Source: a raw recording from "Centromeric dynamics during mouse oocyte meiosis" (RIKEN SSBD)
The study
The collection holds confocal time-lapses of mouse oocytes in meiosis, made to follow SUMO, PIAS ligases, Sgo2 and PP2A at centromeres, and centromeric cohesion.

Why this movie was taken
It is one of a set of recordings of oocytes expressing mEGFP-tagged PIAS1, PIAS2 or PIAS4; this one has mEGFP-PIAS2. No drug or other treatment is stated, and strain and genotype are not given. Left panel: fluorescence, a maximum projection of 17 planes 1.5 µm apart, so depth is lost. Green is mEGFP-PIAS2; magenta is not named for this set and is probably H2B-mCherry (chromosomes). Right panel: transmitted light, middle plane only. 220 frames, about 3.03 min apart, 0 to 663.3 min from the start of recording; the meiotic stage at the first frame is not recorded. 0.166 µm per pixel, field 43 µm. Jumps of the whole field are probably the microscope re-centring on the chromosomes. Images are smoothed, gamma 0.8, with one fixed contrast per channel for this movie, so a weak channel may show mostly background; bleaching is uncorrected. It was not chosen for what it shows and may be uneventful.
Question the movie was meant to answer (inferred): where is mEGFP-PIAS2 in the oocyte relative to the chromosomes, and does this change over time in meiosis?

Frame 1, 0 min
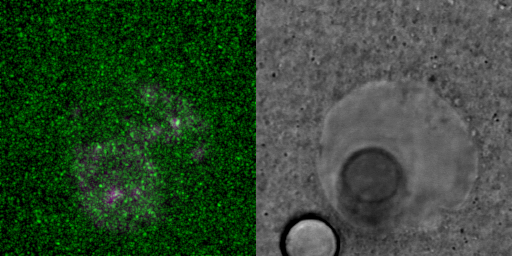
This is a fully grown mouse oocyte still in prophase I arrest: transmitted light shows an intact germinal vesicle, about 26 µm across, holding one large nucleolus roughly 10 µm wide. Its outline is smooth apart from a shallow indentation, which could precede breakdown but does not prove it. The round refractile droplet beside the nucleus is probably oil left from microinjecting the mRNAs.

The chromatin, reported by the presumed H2B-mCherry, is still decondensed. It forms a faint shell around the nucleolus with a few denser patches, probably clustered pericentromeric heterochromatin, and a strand reaching into the nucleoplasm. mEGFP-PIAS2 is weak and noisy but clearly follows this chromatin, where it is roughly 1.6 times as bright as in the cytoplasm, with brighter spots at or beside some dense patches. The chromatin-poor nucleoplasm exceeds the cytoplasm by only about a fifth. PIAS2 is therefore a nuclear, mostly chromatin-associated protein at this stage, probably at low expression.

When CDK1 activates, the envelope should dissolve, chromosomes condense and a spindle assemble; separase then cleaves arm cohesin at anaphase I while Sgo2–PP2A protects centromeric cohesin. PIAS proteins are SUMO E3 ligases, and SUMO acts at centromeres in other meiotic systems. The recording asks whether PIAS2 joins the chromosomes, particularly centromeres, and when.

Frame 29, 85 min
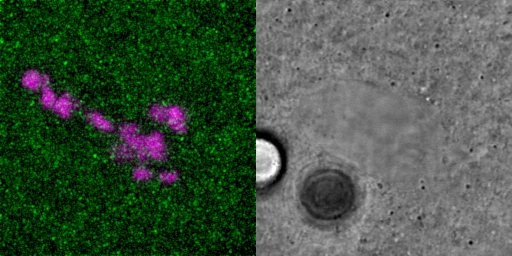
The oocyte has resumed meiosis. The nucleolus is intact at 30 min, dissolving at 33 min and gone by 36 min, while the sharp nuclear boundary fades between 33 and 42 min, probably as CDK1 disassembles the nucleolus and lamina. The dark round body now beside the old nuclear region is probably a second oil droplet coming into focus, since a blurred shadow already lay next to the intact nucleolus.

mEGFP-PIAS2 leaves first. Its chromatin enrichment and slight nucleoplasmic excess hold at full strength to 24 min, fall at 27 min and are gone by 30 min, while nucleolus and nuclear outline are still visible. PIAS2 was probably released from chromatin and leaked out as the envelope became permeable, ahead of its visible collapse. Bleed-through from H2B should have grown with condensation, so the early signal was real; nothing above the surroundings remains on the condensed chromosomes.

Chromatin condenses meanwhile. The perinucleolar shell becomes coarse threads by 42 min, then compact clumps that spread from about 18 to 29 µm between 58 and 85 min, some in a chain. Microtubule or actin forces may be pulling them apart in early prometaphase. The granule-poor zone that persists could be former nucleoplasm or a forming spindle.

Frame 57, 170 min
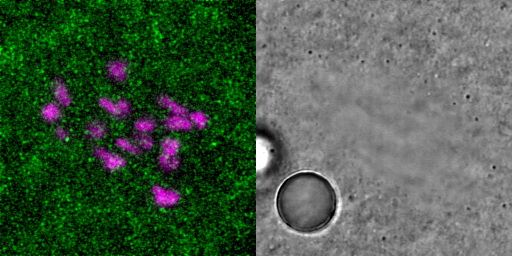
The oocyte is in prometaphase I, and its chromosomes are resolving into individual bodies without yet forming a plate. The clumped chain stretches to roughly 35 µm by 100-112 min and separates into about 15 compact bodies. These are probably bivalents, with some of the expected 20 overlapping in projection. The array then shortens to about 28 µm by 170 min and becomes rounder. In other mouse oocytes, a microtubule mass assembled by acentriolar organising centres gathers bivalents around itself before stable kinetochore attachment. That would explain the shift from spreading to gathering, though no microtubules are labelled here.

The granule-poor zone loses its clear edge, so its boundary was probably a remnant of the nuclear region as cytoplasm mixes in.

mEGFP-PIAS2 still shows no reproducible centromeric or chromosomal enrichment; isolated specks beside chromosomes are no brighter than noise. From about 142 min, the green-channel signal looks patchier and stronger in surrounding cytoplasm than around the chromosomes. PIAS2 may be accumulating there, or organelle autofluorescence may be excluded from the spindle region.

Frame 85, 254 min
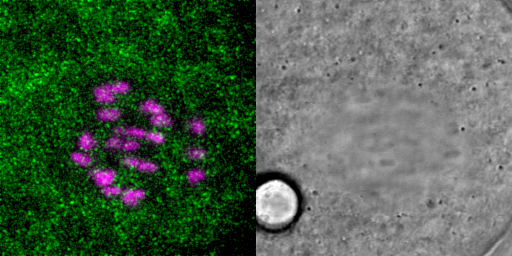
The oocyte is moving through prometaphase I: a bipolar spindle is probably organising, and its bivalents are beginning to orient along it. The chromosome array tightens from about 28 to 23 µm, and by 239-254 min it resolves into roughly 20 bodies, as expected for a mouse oocyte. Many now lie elongated parallel to one another, as if homologous kinetochores were being pulled towards opposite poles. Transmitted light supports this, with fine streaks along the same axis inside an oval, granule-poor zone that probably excludes organelles. No plate has formed, and three bivalents remain apart towards one end, so congression is incomplete.

The array's centre ends only 2-3 µm farther from the oil droplet, and its nearest bivalent stays about 10-11 µm from it, so much of that change reflects the array tightening. The oocyte margin is now in view, but nothing here shows the spindle travelling toward it.

mEGFP-PIAS2 still has no consistent centromeric focus; pale specks on some bivalents do not persist. The green-channel signal falls near and beyond the oocyte margin, so much of the cytoplasmic signal comes from the cell, either PIAS2 or autofluorescence.

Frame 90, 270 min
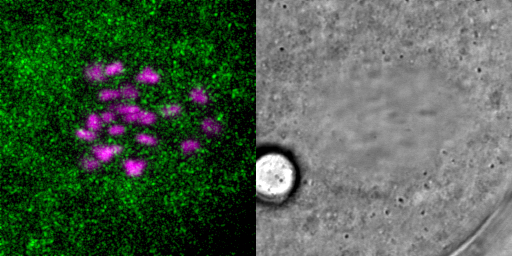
The oocyte remains in prometaphase I, and its bivalents are being jostled along the presumed spindle axis rather than collected into a plate. Most still lie elongated roughly parallel, but the array narrows only slightly across that axis and lengthens from about 23 to 24 µm along it. The three outlying bivalents stay apart at one end, and another drifts about 3 µm from its neighbours toward them. These movements probably reflect changing kinetochore attachments or chromosome-arm forces, since stable end-on attachment develops slowly in other mouse oocytes.

The oval granule-poor zone persists. Several of its dark streaks coincide with bivalents, so part of what I took for spindle fibres at 254 min was chromosomes in the middle plane. Chromosomes, droplet and oocyte margin keep similar spacing, so the spindle shows no clear migration toward the cortex.

mEGFP-PIAS2 is unchanged: its pale specks on bivalents shift between frames, giving no evidence of stable centromeric recruitment.

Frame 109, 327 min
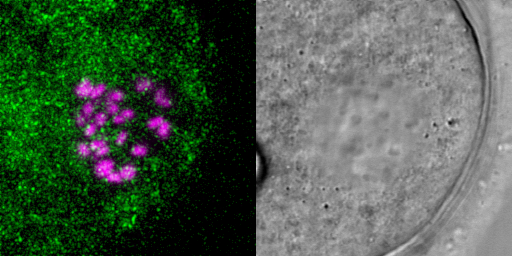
The oocyte is still in prometaphase I, but its bivalents are gathering toward one region. The three outliers stay distinct to about 288 min, then rejoin the others as the array shortens steadily from about 24 to 16 µm along the presumed spindle axis, while its width falls only from about 19 to 17.5 µm. This could be congression, with attachments and arm forces moving bivalents toward the equator. No plate has formed, and a sparse gap still separates several bivalents from the main group.

Spindle tilt is a strong alternative: bivalents look rounder and less parallel, and the granule-poor zone also shortens, as foreshortening in projection would produce.

The array's centre comes about 3 µm closer to the oocyte margin between 297 and 327 min, though its near edge advances only about 1 µm; migration is therefore unproven.

The green-channel signal falls outside the oocyte and is weaker around the chromosomes. Pale specks on bivalents remain inconsistent, so centromeric mEGFP-PIAS2 is still not established.

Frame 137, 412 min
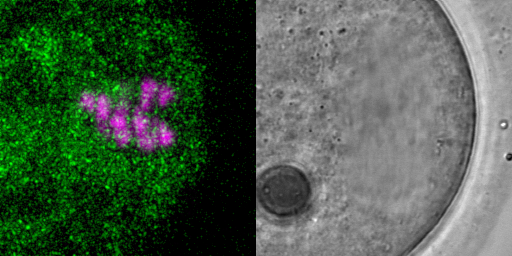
The oocyte remains in late prometaphase I, and its spindle has probably rotated while the bivalents gather toward a plate. From 327 to 354 min most bivalents look compact and lie scattered over a rounded area about 18 µm across. By 385 min many lie elongated in parallel along a new direction, roughly following the nearby cortex. The granule-poor zone lengthens the same way and carries fine streaks, probably spindle fibres. This favours spindle tilt over congression as the main cause of the shortening I described at 327 min.

The array narrows most between 397 and 412 min, from about 17 to 12.5 µm along the new axis, as two outlying bivalents merge with the main band. Congression probably contributes, but further tilt could too. The band remains uneven, with a group offset to one side, and no homologues separate.

The array's centre keeps approaching the margin, from about 18 to 14.6 µm, mostly before 394 min, and its leading edge gains 1-2 µm. Added to the approach already seen by 327 min, this suggests slow spindle relocation toward the cortex, though rotation and narrowing account for part of it. mEGFP-PIAS2 remains mostly outside the spindle region, without persistent centromeric foci.

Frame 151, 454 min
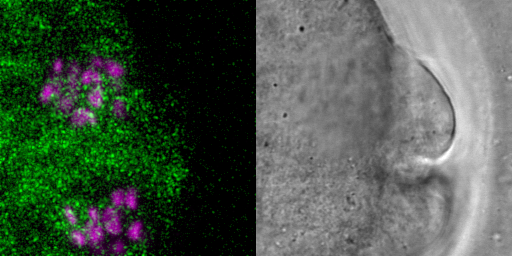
The oocyte has entered anaphase I: homologous chromosomes have separated along a spindle lying beside the cortex. Between 427 and 439 min bivalents stretch in parallel, as if under bipolar tension, in an array about 15 µm long. They never form a tight plate, so the narrowing at 412 min was probably partly tilt. At 448 min the array breaks into more, smaller bodies; by 454 min two sets lie about 22 µm apart. Presumably the anaphase-promoting complex freed separase to cleave arm cohesin, while protected centromeric cohesin kept sister chromatids paired.

The cortex responds within the same 6 min, bulging beside each set with a cleft between. In other mouse oocytes, chromatin-generated Ran-GTP can drive cortical actomyosin; here that could produce two bulges because both sets are near the cortex. No polar body has been cut off.

mEGFP-PIAS2 shows only inconsistent specks on chromosomes. Green signal now fills the gap between the sets, probably cytoplasm overlying or entering the midzone rather than specific recruitment.

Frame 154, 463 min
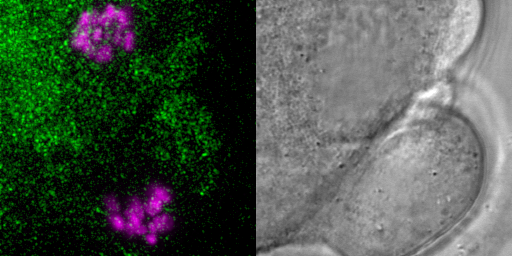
The oocyte is in late anaphase I and is turning a cortex-parallel division into polar body extrusion. The chromosome sets move from about 22 to 31 µm apart in 9 min, a steady ~1 µm/min, probably mostly through spindle elongation. Each set also compacts, most clearly the one remaining in the oocyte, which shrinks from about 14 to 10.5 µm across.

The cortical symmetry breaks meanwhile. One bulge shrinks and crumples into the cleft, while its neighbour swells into a large lobe containing the other chromosome set. The retained set ends deeper beneath the cortex, suggesting the spindle is rotating. In mouse meiosis II, similar rotation lets one of two protrusions regress; a comparable mechanism could operate here, with an actomyosin furrow deepening between sets. The lobe is increasingly demarcated, but abscission is not shown.

mEGFP-PIAS2 signal clears from much of the midzone, supporting overlying cytoplasm rather than specific recruitment at 454 min. It remains in oocyte and lobe cytoplasm, without persistent chromosomal foci.

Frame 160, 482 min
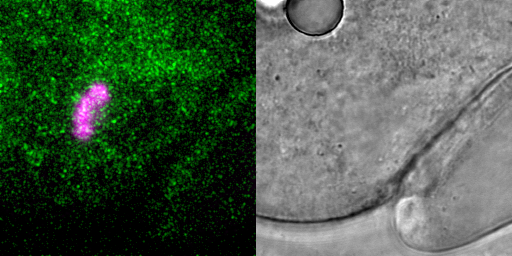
The oocyte is completing first polar body extrusion: chromosome separation has plateaued while the spindle swings across the division plane. The sets stay about 30-31 µm apart to 476 min, but the line joining them turns from roughly 55° to nearly perpendicular to the oocyte-lobe boundary. The losing bulge flattens, its last folds no longer distinct by 476 min. Both support the rotation suggested at 463 min. The lobe becomes a sharply bounded, flattened polar body, and the furrow has probably ingressed almost fully; abscission remains unproven. A pale bleb forms at its edge at 479-482 min, probably cortical contractility.

The retained set changes from an open, ring-like cluster 10.5 µm across to a curved bar about 10 × 4 µm. Turning edge-on explains part of this, compaction probably the rest.

The retained set looks paler with mEGFP-PIAS2 signal from 472 min, more so than the polar body set. Weak chromatin association is possible, but overlying cytoplasm or bleed-through could explain it; no discrete centromeric foci appear.

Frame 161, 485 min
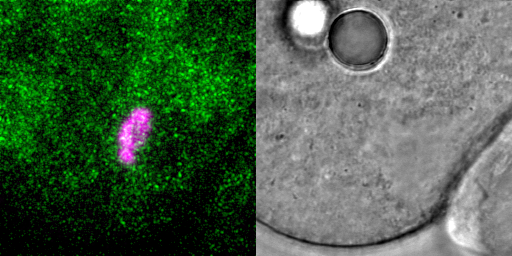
The oocyte is settling after anaphase I, with its retained chromosomes held in place and still condensed. Once the whole-field jump is discounted, the set keeps its distance from the oocyte margin and furrow to within about 1 µm, so spindle rotation has probably slowed. The set still spans about 10 µm, but a dimmer flank now fills its concave side, facing the polar body. This is probably a ring of chromosomes rolling slightly out of edge-on view rather than decondensing. Mouse oocytes normally go on to meiosis II without rebuilding a nucleus.

A smooth, granule-poor zone with weak green-channel signal lies between this set and the furrow, where a central-spindle remnant would exclude organelles. The polar body's pale bleb now looks more like a band along its edge, through contraction or a focus change. Abscission remains undemonstrated.

mEGFP-PIAS2 specks on the chromatin are rearranged again and no brighter than the cytoplasmic grain, so they do not strengthen the case for chromatin association.

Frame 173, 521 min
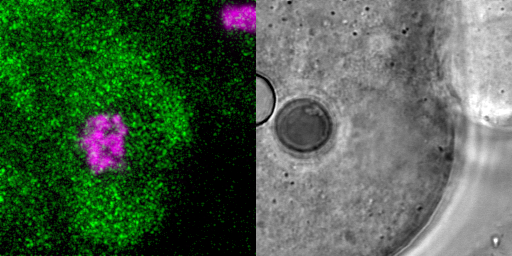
The oocyte's retained chromosomes are probably leaving anaphase I for early meiosis II, loosening without rebuilding a nucleus. Between 497 and 515 min the set widens steadily from about 5 to 7.5 µm while staying about 10 µm long, then holds that width. Dark gaps open within it, so condensed dyads are becoming distinguishable. A ring turning toward face view explains much of this; spreading onto a forming meiosis II spindle could add to it.

The oocyte also seems to roll: droplets, furrow and polar body swing the same way around the set, by roughly 55-75°. The set turns less, so some internal movement or tilt is likely. My 485 min view that rotation had slowed was premature. Polar body chromosomes re-enter the field still compact and about 31 µm away, so separation remains on its plateau.

mEGFP-PIAS2 signal flanks a weaker, granule-poor zone reaching toward the cortex, probably spindle material excluding cytoplasm. Pale specks on chromatin still do not persist, giving no evidence of centromeric recruitment.

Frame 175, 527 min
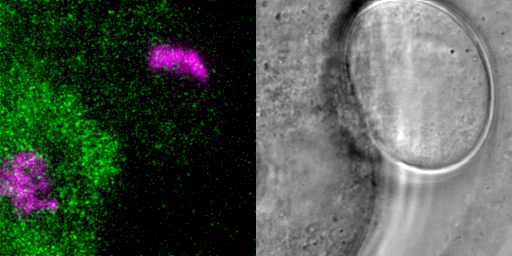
The oocyte is probably still assembling its meiosis II spindle, and its retained chromosomes keep loosening. The set grows from about 7.5 to at least 8.5 µm wide, though it now touches the field edge. A dyad or arm at its corner, barely protruding at 524 min, reaches about 2 µm out by 527 min, perhaps pushed by microtubules or simply revealed by tilt.

The two sets shift together, so this is mainly a field jump; they stay roughly 32 µm apart. The polar body is now nearly all in view as a smooth oval, about 24 µm wide and at least 28 µm long where the field edge cuts its end, holding its chromosomes as a compact curved bar 11 µm long. Its outline also continues along the oocyte side, suggesting nearly complete membrane separation, though a thin bridge could lie in another plane.

mEGFP-PIAS2 channel signal is much weaker in the polar body than around the retained chromosomes. Mitochondria often stay near the spindle in mouse oocytes, so organelle autofluorescence could contribute; depth could too. No centromeric foci appear.

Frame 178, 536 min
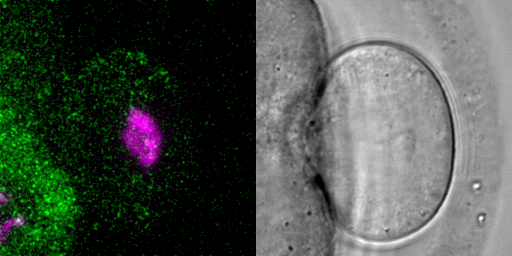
The oocyte and first polar body are probably rolling again, which turns the polar body's anaphase plate toward face view. Its chromosomes change from a curved bar about 4 µm wide to a 7 µm-wide oval with a dimmer centre, still roughly 10 µm long; the dim flank opens by 533 min. They stay condensed, with no sign of a nucleus re-forming.

The protruding retained dyad or arm and the polar body chromosomes come closer in projection, from about 32 to 25 µm in steady steps. Tilt fits best, although the polar body set also shifts about 3 µm toward that cell's centre and could be drifting inside it. The retained set is mostly leaving the field, so its spindle assembly cannot be judged.

The polar body now sits in profile, broadly pressed against the oocyte between two dark creases. Folded membrane blurs their boundary, weakening my 527 min inference of nearly complete separation.

mEGFP-PIAS2 channel signal forms a faint cap in peripheral polar body cytoplasm, possibly organelles. A pale speck on its chromosomes at 533 min becomes a diffuse patch, not an established centromeric focus.

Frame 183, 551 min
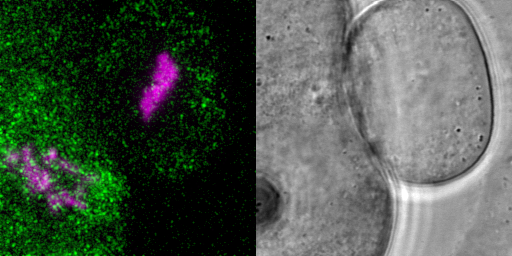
The oocyte is probably in prometaphase II, with a new spindle spreading the retained chromosomes. As they re-enter the field, separate clumps and strands with dark gaps are visible by 545 min, and by 551 min they cover about 16 × 9 µm, still reaching the field edge. The earlier set was about 10 µm long, so turning a ring to face view cannot explain all of this; dyads have really moved apart, probably pushed by microtubules as in prometaphase I. They remain condensed, with no nucleus.

The polar body's chromosomes stay compact. They return to a bar about 4 × 12 µm and turn about 30°, near the centre of that cell, so rolling explains their changing outline better than drift. The creases fade into a smooth boundary, again favouring nearly complete separation, though not proving abscission.

mEGFP-PIAS2 channel signal is strongest in cytoplasm between the retained chromosomes and cortex, possibly organelles around the spindle. A speck on polar body chromatin at 542 min is gone by 545 min, so no centromeric recruitment is shown.

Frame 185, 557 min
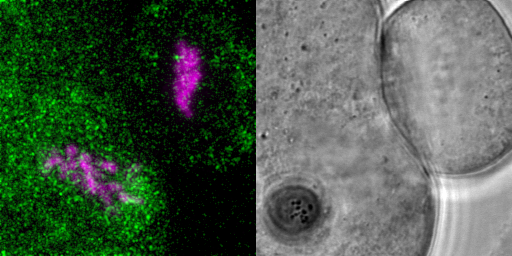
The oocyte remains in probable prometaphase II, with its dyads scattered and no metaphase plate. Now that the retained set is wholly in view, it measures about 17-18 µm long, so the 16 µm I gave at 551 min was cut short by the field edge and this is not clear further spreading. Across that axis the dyads draw together slightly, from about 8 to 6.5 µm, and the dark gap between two rows partly closes. Microtubules may be gathering them, but tilt could do the same. A smooth, granule-poor zone overlaps their cortical side, as a forming spindle would produce.

The polar body's chromosomes stay compact, about 4 × 12 µm, and turn another 20-25° while coming 2-3 µm nearer the retained set in projection, again probably through rolling.

mEGFP-PIAS2 channel signal still concentrates in cytoplasm at the array's cortical end. A bright speck on one dyad at 554 min does not persist, so centromeric recruitment remains unsupported.

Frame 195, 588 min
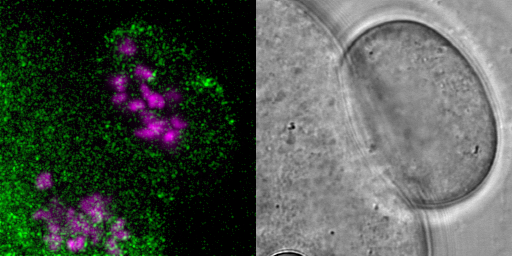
The chromosomes in the first polar body are coming apart, repeating what the oocyte's own set began around 536-551 min. Their bar is still compact at 563 min, loosens from 566 min, splits into clumps by 578 min and forms a dozen or so resolved bodies by 588 min. The array grows from about 12 × 4 to 19 × 9 µm. Turning to face view could explain the widening, but not the extra length. The bodies remain compact, with no nucleus, so the polar body probably shares the oocyte's M-phase state, and its own microtubules may be dispersing dyads. Early chromatin fragmentation remains possible.

In the oocyte, the tightening at 557 min was not the start of a plate: the dyads spread steadily to about 25 × 13 µm by 573-579 min, some isolated, before the field edge cuts them off. Prometaphase II still fits, with congression not established.

mEGFP-PIAS2 channel signal favours peripheral polar body cytoplasm over its chromosomes. Specks on both sets keep changing, so centromeric recruitment remains unsupported.

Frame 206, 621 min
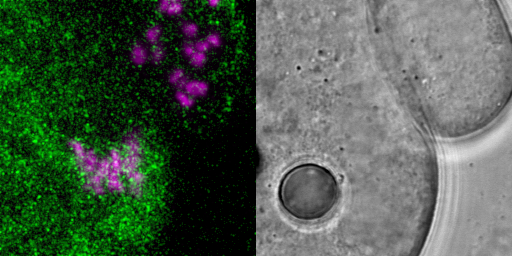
The oocyte is probably moving from scattering to gathering its dyads in prometaphase II, while the polar body's dyads keep dispersing. In the oocyte, one faint dyad lags about 5 µm from the main group at 606-609 min and rejoins it by 612-615 min. Its return brings the array from about 17 to 11 µm in that direction, while the main group itself changes little, staying about 12-14 µm long and 9-10 µm wide. This is recovery of a straggler more than compaction of the whole set. Several dyads are now elongated roughly in parallel, as growing kinetochore attachment would produce, though tilt may contribute; no plate has formed. The array stays about 6 µm from the cortex, in step with the droplet, so its shift is a field jump.

The polar body's array widens from 9 to about 15 µm and reaches roughly 20 µm long by 609 min. Some 15-17 similar, compact bodies fit 20 overlapping dyads, weakening the fragmentation I raised at 588 min. Without a stable bipolar spindle, they may simply fail to congress.

mEGFP-PIAS2 channel signal surrounds the retained array, mainly cortically. Retained chromatin looks paler than polar body chromatin, matching the brighter cytoplasm around it rather than centromeric recruitment.

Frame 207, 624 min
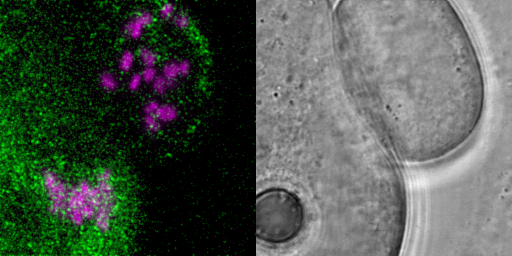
The oocyte's dyads are holding their gathered, still plate-less arrangement in probable prometaphase II. The array stays about 12 × 10.5 µm, so the shortening of the last 15 min makes no further progress here. Its dyads keep roughly the same pronged pattern, though those on the cortical flank look more distinct, through focus or slight reorientation. Relative to the droplet and furrow, the array slides about 2 µm away from the furrow, possibly spindle movement or slight rolling.

In the polar body, the dyads remain compact and dispersed. Several shift 1-2 µm relative to neighbours that barely move, probably jostled by microtubules without stable attachment. Now nearly all in view, they span about 21 × 15 µm, little more than at 609 min, so dispersal has probably levelled off.

mEGFP-PIAS2 channel signal still surrounds the retained array and rims the outer polar body cytoplasm; chromosomal specks rearrange again, so no centromeric recruitment is shown.

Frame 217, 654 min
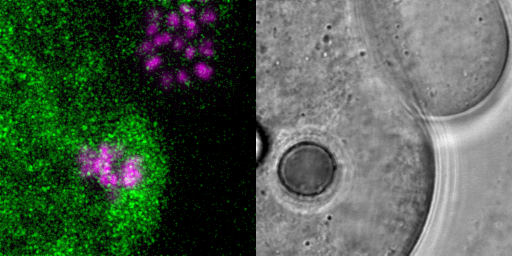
The oocyte's dyads are drawing together further in probable prometaphase II, but not into a stable plate. The pronged outline softens by 639-645 min, and the array narrows from about 10.5 to 7 µm by 648 min while staying 11-12 µm long, as congression or spindle tilt would produce. By 654 min a dark cleft separates a small cortical group from the rest, and a faint dyad hangs below. This is probably regrouping or tilt, not anaphase II: the groups are unequal and the array does not lengthen. It stays about 6 µm from the cortex but slides nearly 3 µm along it, away from the furrow, relative to the droplet.

In the polar body, about 16 compact dyads become more evenly spaced, some around a dark centre at 648 min. They may lie over a disorganised microtubule mass; there is still no plate or nucleus.

mEGFP-PIAS2 channel signal remains strongest in cytoplasm between the retained array and cortex, while the polar body's rim fades, perhaps through rolling. The palest chromatin lies nearest that bright cytoplasm, favouring overlap over centromeric recruitment.

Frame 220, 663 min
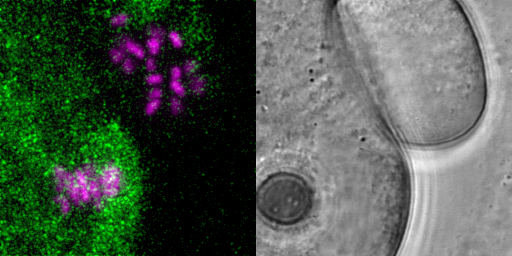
The oocyte ends the recording in probable prometaphase II, with its dyads regrouping but not aligned. The cleft seen at 654 min narrows and the cortical group rejoins the others in an uneven array still about 11 µm long, which argues further against anaphase II. Relative to the droplet, the array shifts about 2 µm back toward the furrow by 657 min and then holds, so the earlier slide was probably spindle jostling or tilt rather than migration.

In the polar body, the rounded array reorganises into loose rows, two nearly parallel and about 4 µm apart, with several elongated dyads. Rolling or microtubule forces could produce this. The roughly 17 bodies have neither doubled nor shrunk, so sister separation is not indicated.

mEGFP-PIAS2 channel signal remains cytoplasmic, strongest around the retained array's cortical end, and reappears in outer polar body cytoplasm. Specks on retained chromatin keep changing. After the weak germinal-vesicle enrichment, this movie shows no stable centromeric recruitment, though faint binding could be hidden by overlap, noise or bleaching.

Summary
The mouse oocyte leaves prophase I arrest, divides asymmetrically and probably enters meiosis II. Its nucleolus and germinal vesicle boundary are lost between 30 and 42 min, probably through CDK1 activation, and chromatin condenses into bivalents. These spread to about 35 µm by 100-112 min, then gather as a bipolar spindle probably organises. Between about 300 and 412 min the array's centre comes about 7 µm nearer the cortex as the spindle turns parallel to it. By 427-439 min bivalents stretch in parallel, without forming a tight plate in projection.

Homologues separate at 448-454 min, presumably by separase cleavage of arm cohesin, beside the cortex. Two bulges form; one regresses while the sets reach about 31 µm apart (463 min) and the spindle rotates, as described for meiosis II (PMC8448345). The other bulge becomes the first polar body by about 482 min, though abscission is not shown.

The retained chromosomes loosen from about 497 min and scatter as probable dyads to about 25 µm by 573-579 min; those in the polar body follow from 566 min. Both sets stay condensed without a nucleus. At 663 min the oocyte's dyads are gathered but unaligned, probably in prometaphase II.

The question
The movie answers partly. At 0-24 min mEGFP-PIAS2 is nuclear and follows germinal-vesicle chromatin, with spots at or beside dense patches. It is gone by 30 min, before the nucleolus and nuclear outline disappear. From then to the end, its signal neither follows chromatin nor forms foci above noise; it is mainly cytoplasmic, and pale retained chromatin lies where cytoplasm is bright. This oocyte does not show that PIAS2 never binds. In two other mEGFP-PIAS2 oocytes of the set, distinct chromosomal foci, probably centromeric, appear: in one from late prometaphase I, in the other weakly at anaphase I and strongly in meiosis II. Low expression here, suggested by the noisy signal, is the likeliest reason they are missing. There is no centromere marker or uninjected control, and bleaching and autofluorescence remain.

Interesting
1. PIAS2 leaves the nucleus before the germinal vesicle visibly breaks down, between 24 and 30 min; one other PIAS2 oocyte also loses it while nucleolus and outline persist. Early release from chromatin or envelope permeabilisation could explain this. I am confident of the order, unsure of the cause. Co-image an inert nuclear dextran and lamin.

2. The first polar body is large, about 25 × 31 µm at 530 min, but mEGFP-PIAS1, PIAS2 and PIAS4 oocytes of the set also make polar bodies roughly 28-33 µm long, so this is not specific to this cell. Elsewhere, limiting spindle migration after anaphase onset enlarges polar bodies (PMC6168559). Image whole oocytes with labelled tubulin and actin, and compare uninjected controls.

3. Polar body dyads disperse from 566 min, about 20-30 min after the oocyte's, and those of another PIAS2 oocyte also scatter. Both compartments may retain M-phase activity, with polar body microtubules unable to align dyads. Dispersal is clear and the mechanism speculative. Meiosis II dyads remain unaligned about 215 min after anaphase here and in that oocyte, so slow alignment may be ordinary for these conditions. Test with labelled tubulin, a CDK1 sensor, 3D stacks, and mEGFP-only and unilluminated oocytes.

